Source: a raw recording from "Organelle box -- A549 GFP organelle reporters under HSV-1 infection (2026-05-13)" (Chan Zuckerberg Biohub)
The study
Live human lung adenocarcinoma cells (A549), each well carrying one GFP-tagged organelle marker, are filmed either uninfected or infected with mCherry-tagged herpes simplex virus 1 (HSV-1) at MOI 3, on a spinning-disk confocal. The collection allows organelles to be compared with and without infection.

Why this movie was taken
It is one of 9 uninfected control fields for this marker (well A2); 16 infected fields come from well B2. It was not chosen for what it shows. Four panels show one field: top left, GFP-tagged GOLGA2, a Golgi marker (maximum projection, which may not span the full cell depth); top right, label-free phase, one plane; bottom left, the virus's mCherry channel, one plane; bottom right, Hoechst (DNA), one plane. There are 8 frames, 3 h apart, from 0 to 21 h after virus was added to the infected wells. 0.352 µm per pixel. Contrast is fixed; fluorescence is shown with gamma 0.7 and the brightest parts can saturate. Bleaching, drift and focus are uncorrected. Cells can move, divide or detach unseen between frames, and fields of one well may overlap.

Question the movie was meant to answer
Without virus, do the Golgi marker, cell shape, nuclei and cell number change over 21 h, and how?

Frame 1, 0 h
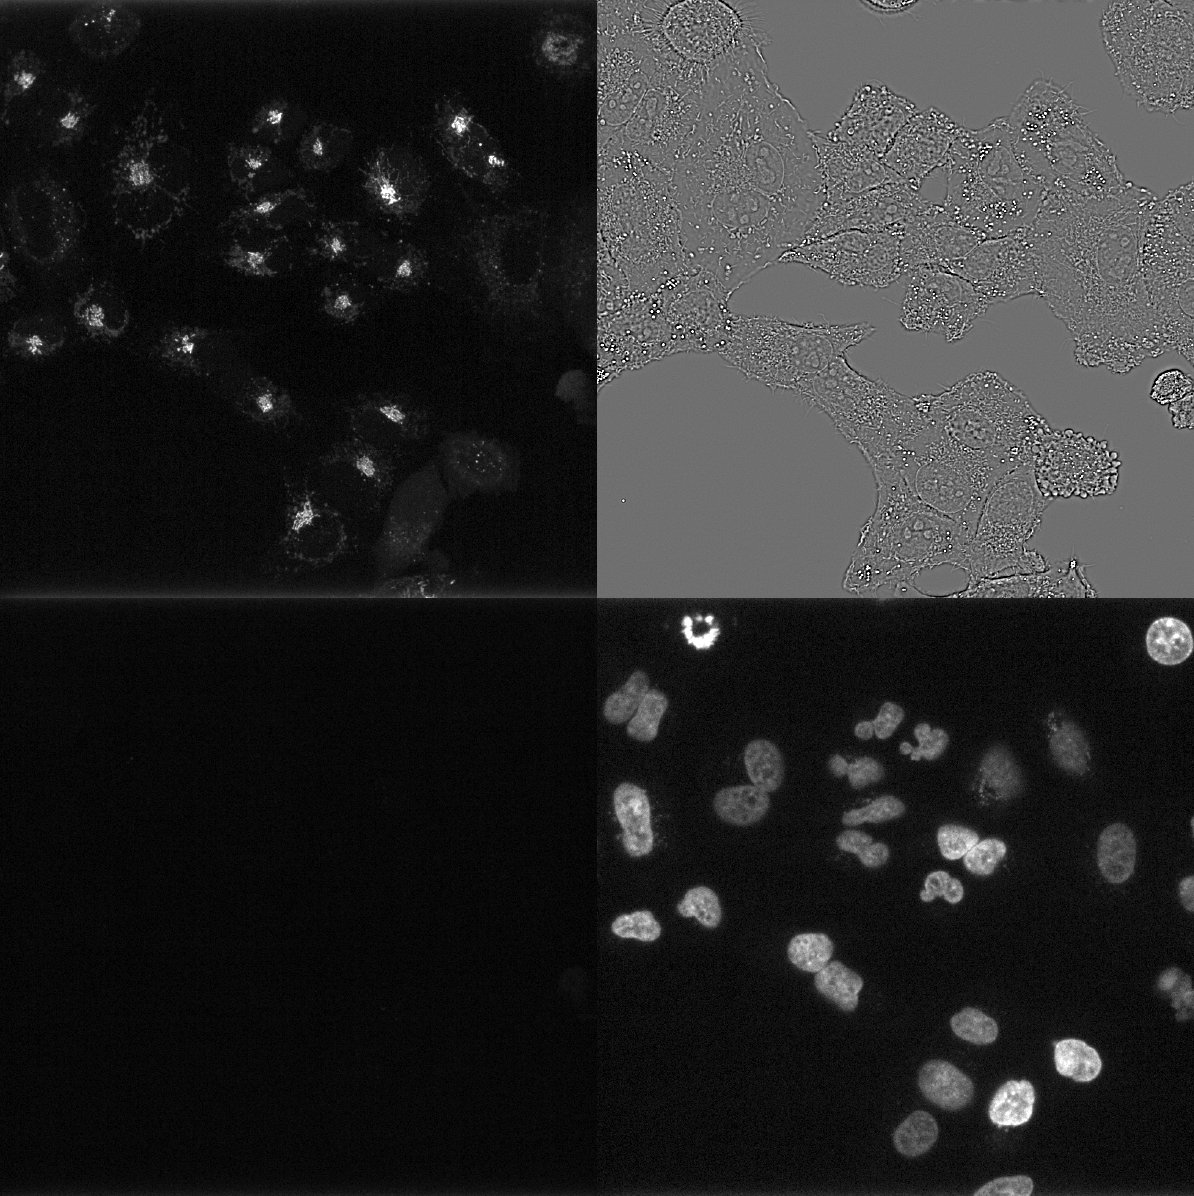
These A549 cells are lung adenocarcinoma epithelium growing as a loose, spread sheet with cell-free gaps. GOLGA2 (GM130) is a cis-Golgi matrix protein that helps tether incoming ER-derived vesicles and link stacks into a ribbon, which microtubule motors normally hold near the centrosome. HSV-1 is known to disperse this ribbon in other work (PMC5572415), so this uninfected field tests how far Golgi, nuclei and cell number change from growth and imaging alone.

Most interphase cells have a compact Golgi beside the nucleus. A few large, flat cells have a looser or scattered one, and GOLGA2 level varies between cells. The population is already cycling: at the top edge, a rounded cell holds its chromosomes in a bright ring, probably a prometaphase rosette seen along the spindle axis, with GOLGA2 reduced to haze and puncta, as expected when the Golgi disassembles in mitosis. A cell in the upper right corner may be about to follow. Its nucleus is round, with coarse, bright chromatin, and its Golgi is still present but opened into a loose ring, which would fit late G2 or prophase.

Nuclei are not uniform. A central group is lobed or has small satellite bodies, perhaps from earlier faulty divisions, and one large cell appears binucleate. One cell is blebbing, and a shrunken clump with fragmented DNA is probably dying. The virus channel is essentially empty, so these irregularities exist without detectable infection.

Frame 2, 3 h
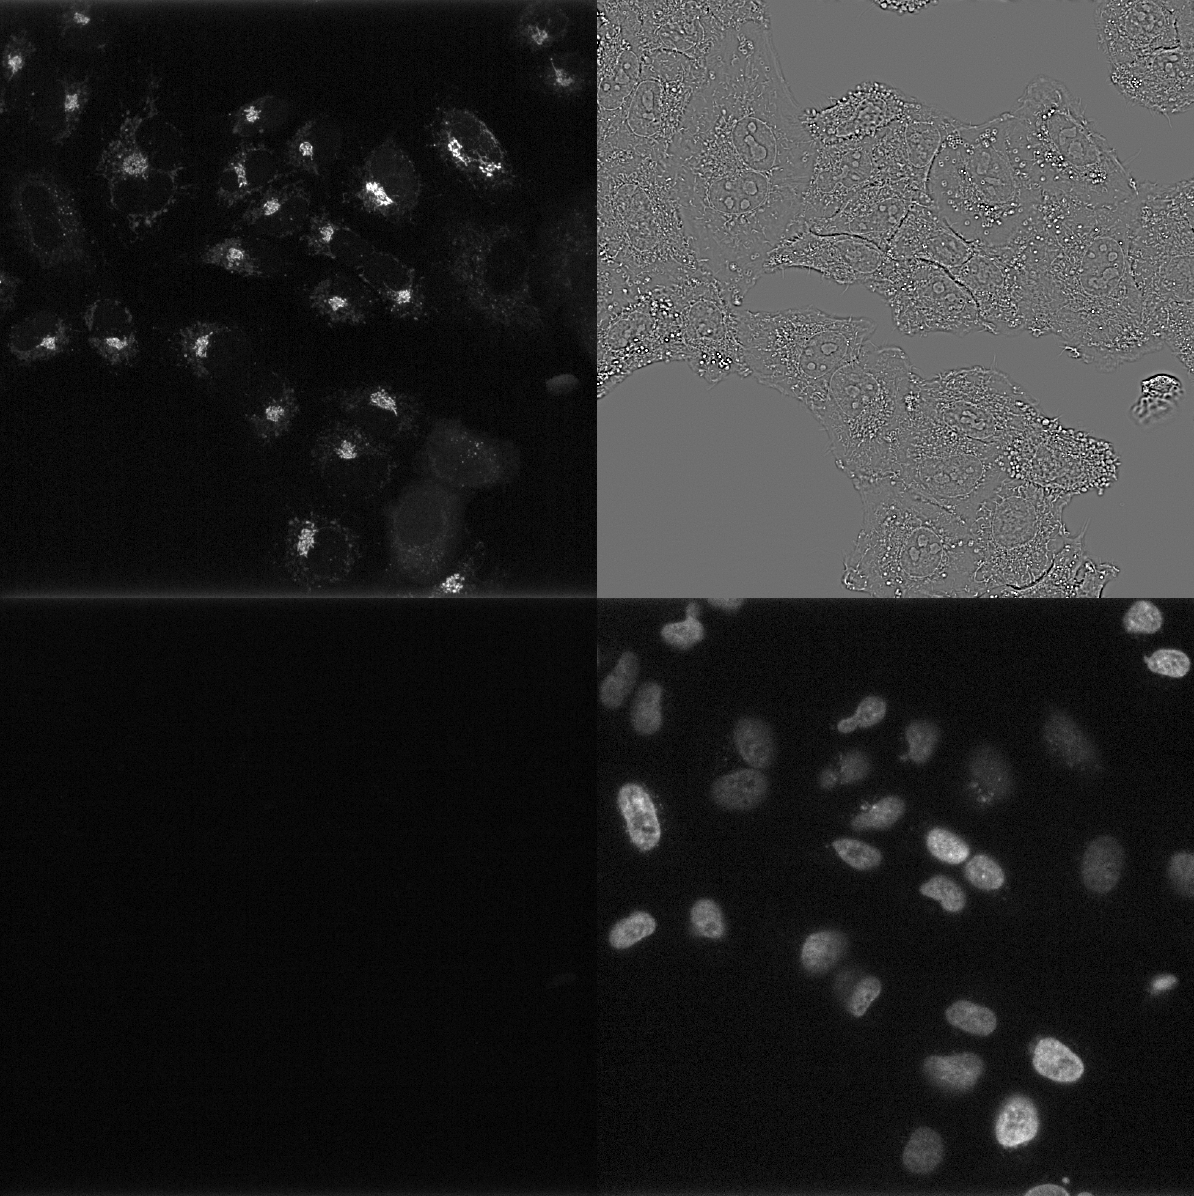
The cells are completing mitosis and rebuilding their Golgi. The cell in the upper right corner has become two adjoining flat cells, each with an interphase nucleus and a compact GOLGA2 patch. At 0 h it still had one Golgi, opened into a loose ring, so Golgi partition, mitosis and recompaction fit within 3 h. The prometaphase cell at the top edge has probably divided too: a lobed nucleus with a compact Golgi lies there now where there had been only haze and puncta, but its sister may be cut off by the edge.

Several lobed central nuclei have become oval or kidney-shaped without dividing. This weakens my faulty-division idea; reversible squeezing by the cytoskeleton as cells spread is likelier, though a single plane can hide lobes. The blebbing cell has begun to spread, suggesting recovery, although its free margin is still beaded with blebs. The dying clump has condensed to one small DNA body.

Elsewhere Golgi stay juxtanuclear, although one cell's two patches now form a band along its nucleus. Hoechst in the nuclei is about a third weaker, which may be bleaching or focus. No virus signal appears.

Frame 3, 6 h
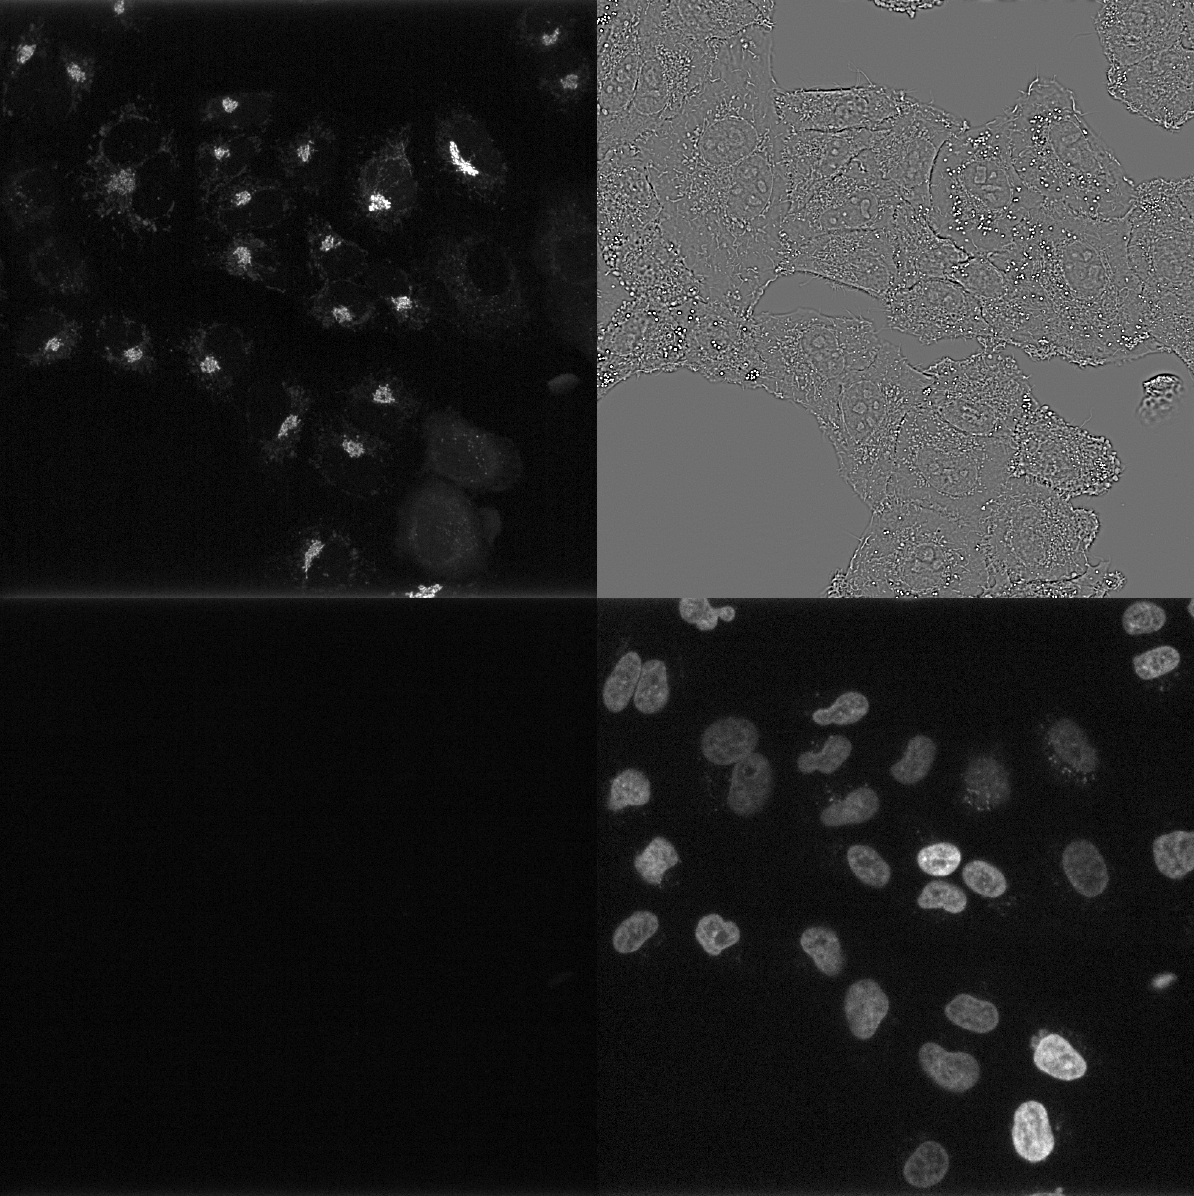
One more cell has divided, keeping this uninfected population growing. At the left edge, the cell with one large, Hoechst-rich nucleus is replaced by two smaller nuclei, each holding about half of its Hoechst signal, as expected if they are sisters. The mother had only weak GOLGA2 puncta ringing its nucleus. Both sisters also lack a bright Golgi and keep dim haze and puncta, so weak marker expression was probably inherited. Mitosis itself fell between frames.

Elsewhere, interphase Golgi stay juxtanuclear. In the upper-right droplet-rich cell, the band and its looser fringe have contracted into one bright strip, perhaps as microtubule motors gathered the ribbon. The large cell's two nuclei have shifted around each other while sharing one loose Golgi, supporting binucleation.

Nuclei are sharper, yet their Hoechst has recovered only slightly and remains about a quarter below its 0 h level. Focus therefore explains a small part of the earlier loss; bleaching or loss of dye is likelier for the rest. Some central nuclei remain lobed, so squeezing does not explain them all. Hoechst puncta around nuclei in granule-filled cells may be dye in lysosomes. The virus channel stays empty.

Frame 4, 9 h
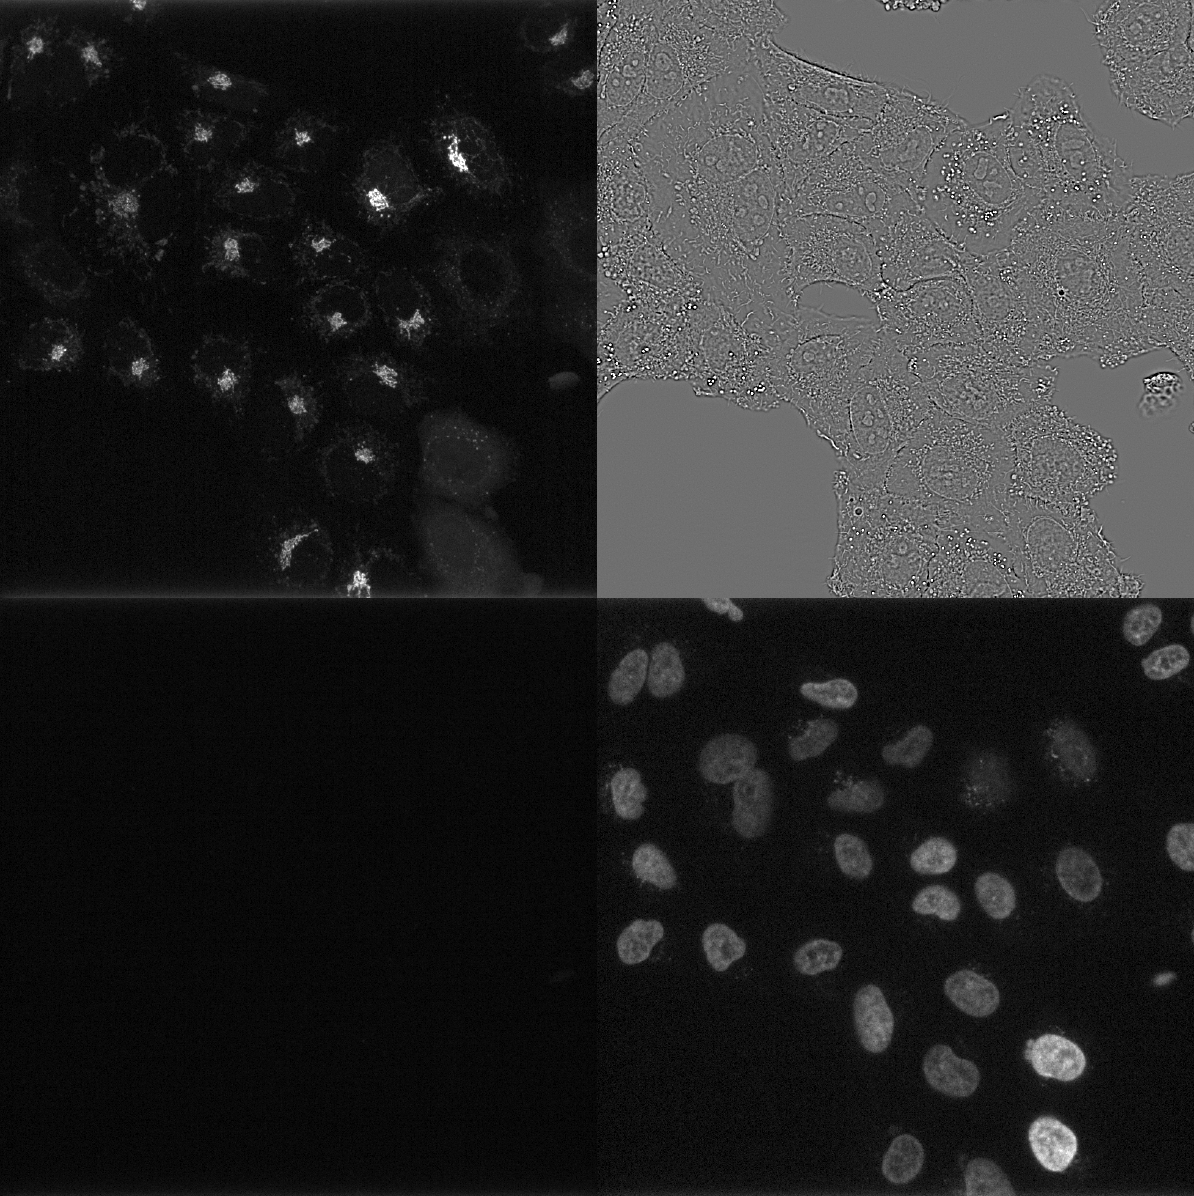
These cells are now mainly spreading and rearranging, with no visible mitosis. The same nuclei persist, and the extra one at the bottom edge belongs to a cell moving into view with its Golgi. The sheet's upper margin has advanced into open space as a smooth arc. Below the centre, cells from either side have met, closing the last channel to the right and leaving the inner gap as a small enclosed hole. This probably reflects protrusion plus actomyosin tension along the free edge.

GOLGA2 stays juxtanuclear as cells shift, so ribbons travel with their nuclei. The upper-right ribbon has loosened again into a strip with scattered pieces, so its earlier contraction was a reversible fluctuation. A bottom cell's Golgi has stretched along its nucleus. The left-edge sisters still lack bright Golgi 3 h on, which favours weak expression over delayed reassembly.

Several nuclei have become rounder or more oval, while Hoechst puncta are more evident beside two central ones, consistent with lysosomal dye but sensitive to focus. The brightest central nucleus has lost over 40% of its Hoechst signal while hardly widening, so flattening does not account for it; chromatin decondensation or its position in the single plane might. No virus signal appears.

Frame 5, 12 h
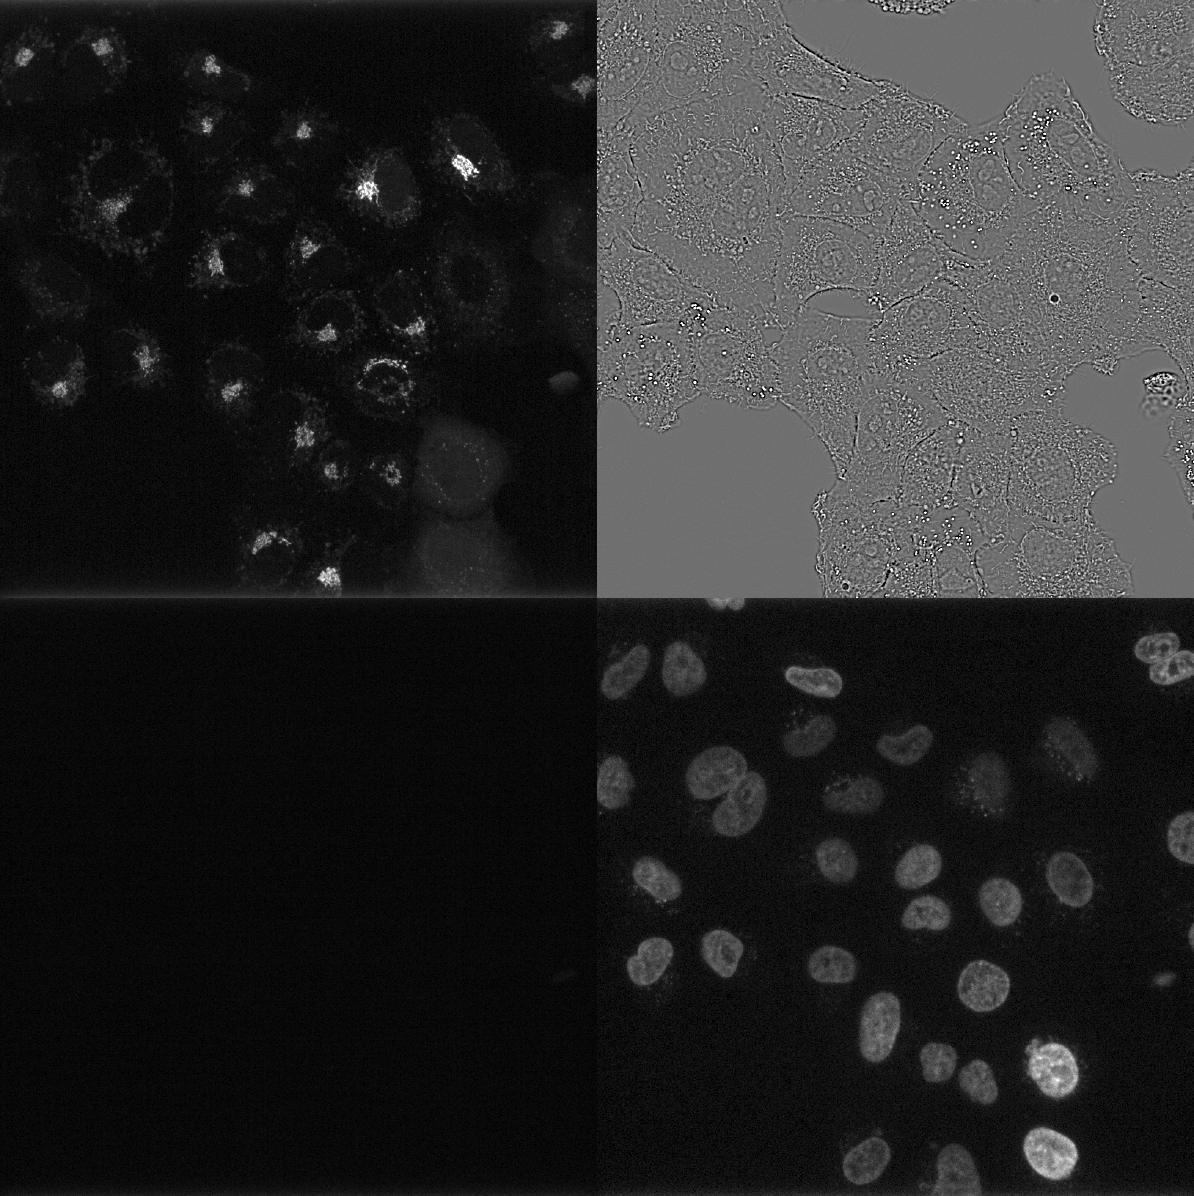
Division has resumed. Below the centre, the cell that had one kidney-shaped nucleus and one compact Golgi has become two adjoining flat cells, with a boundary between them in phase. Each daughter has a small nucleus and its own small, bright GOLGA2 cluster, so mitosis and Golgi inheritance again fit within 3 h. One cluster is ring-like, perhaps a ribbon still being relinked.

Its neighbour just above is probably preparing to divide. Its juxtanuclear Golgi has spread into fragments encircling the nucleus, which is now rounder, with coarser chromatin and a sharp rim. In other work, the ribbon unlinks in late G2 and breaks up further in prophase; an interphase rearrangement is not excluded. Such Golgi dispersal therefore occurs without virus.

The upper-right ribbon has compacted again, supporting reversible fluctuation, while its neighbour's Golgi has loosened. The left-edge sisters remain without a bright Golgi, and the inner gap has narrowed further. The virus channel stays empty.

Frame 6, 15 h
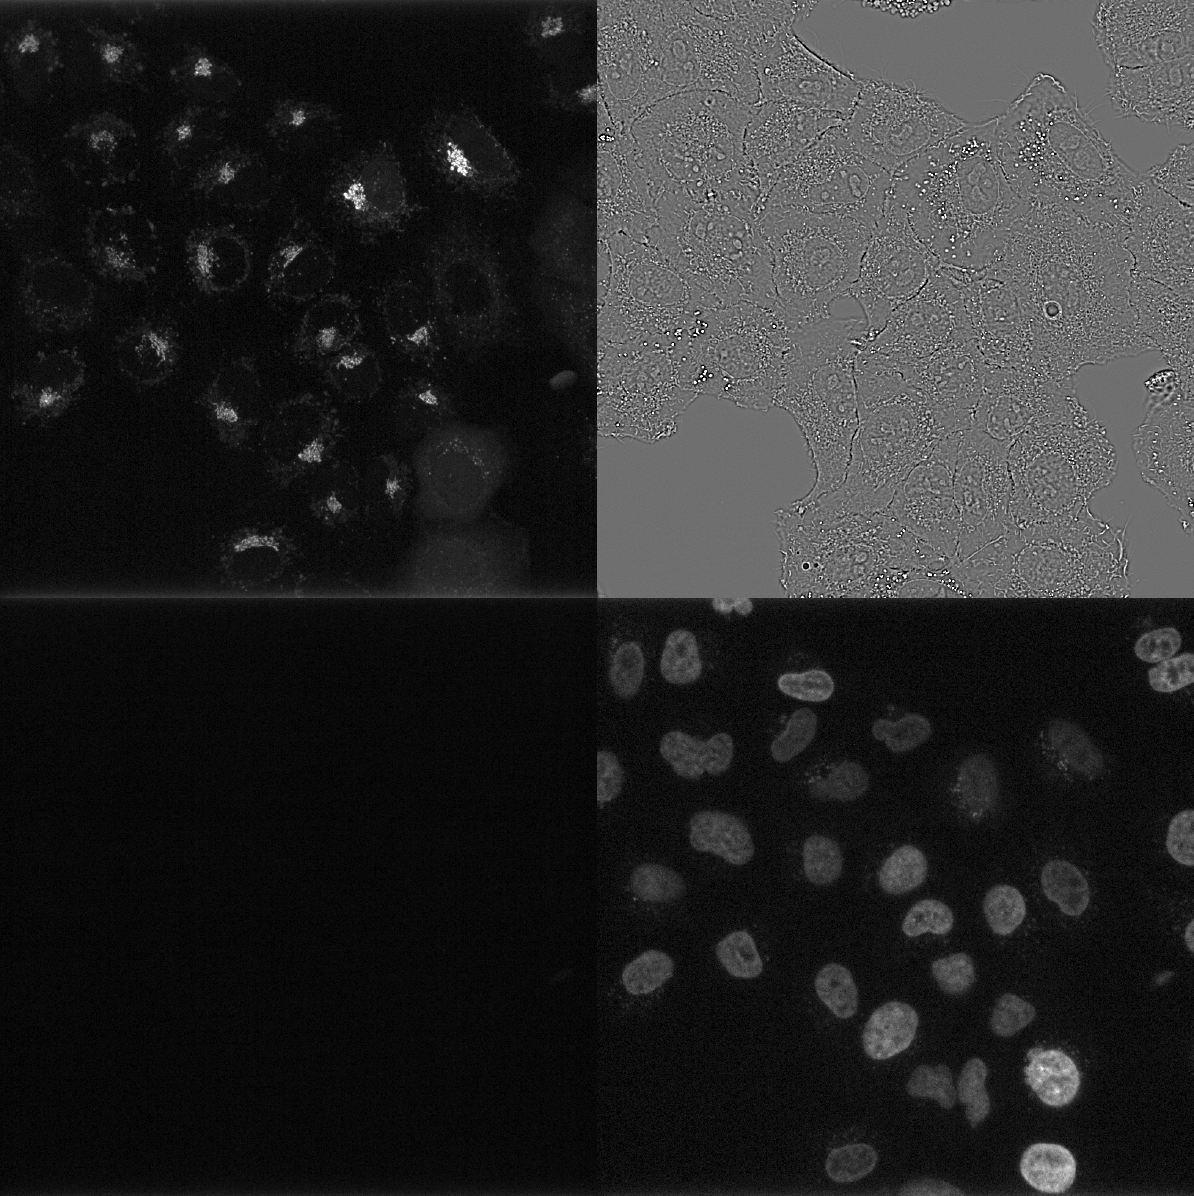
The cell with the encircling Golgi has divided, which supports the earlier reading of pre-mitotic ribbon dispersal. Two smaller nuclei now lie where its single round one was, each beside its own compact GOLGA2 cluster. Just below, the previous daughters remain separate: the ring-like Golgi has closed into a compact patch, consistent with ribbon relinking, while their nuclei have become more irregular.

The large binucleate cell has also probably divided. Its loose shared Golgi is now two, and phase shows two adjoining cells with one nucleus each. In other work, binucleate cells often pool their chromosomes on one spindle and yield two polyploid daughters; the large, lobed nuclei here fit that, with no gain in nuclear number. No mitotic figure was caught, so late separation, or two overlapping cells mistaken for one, remains possible.

Other Golgi stay juxtanuclear, and the inner gap has almost closed as neighbours spread. No virus signal appears.

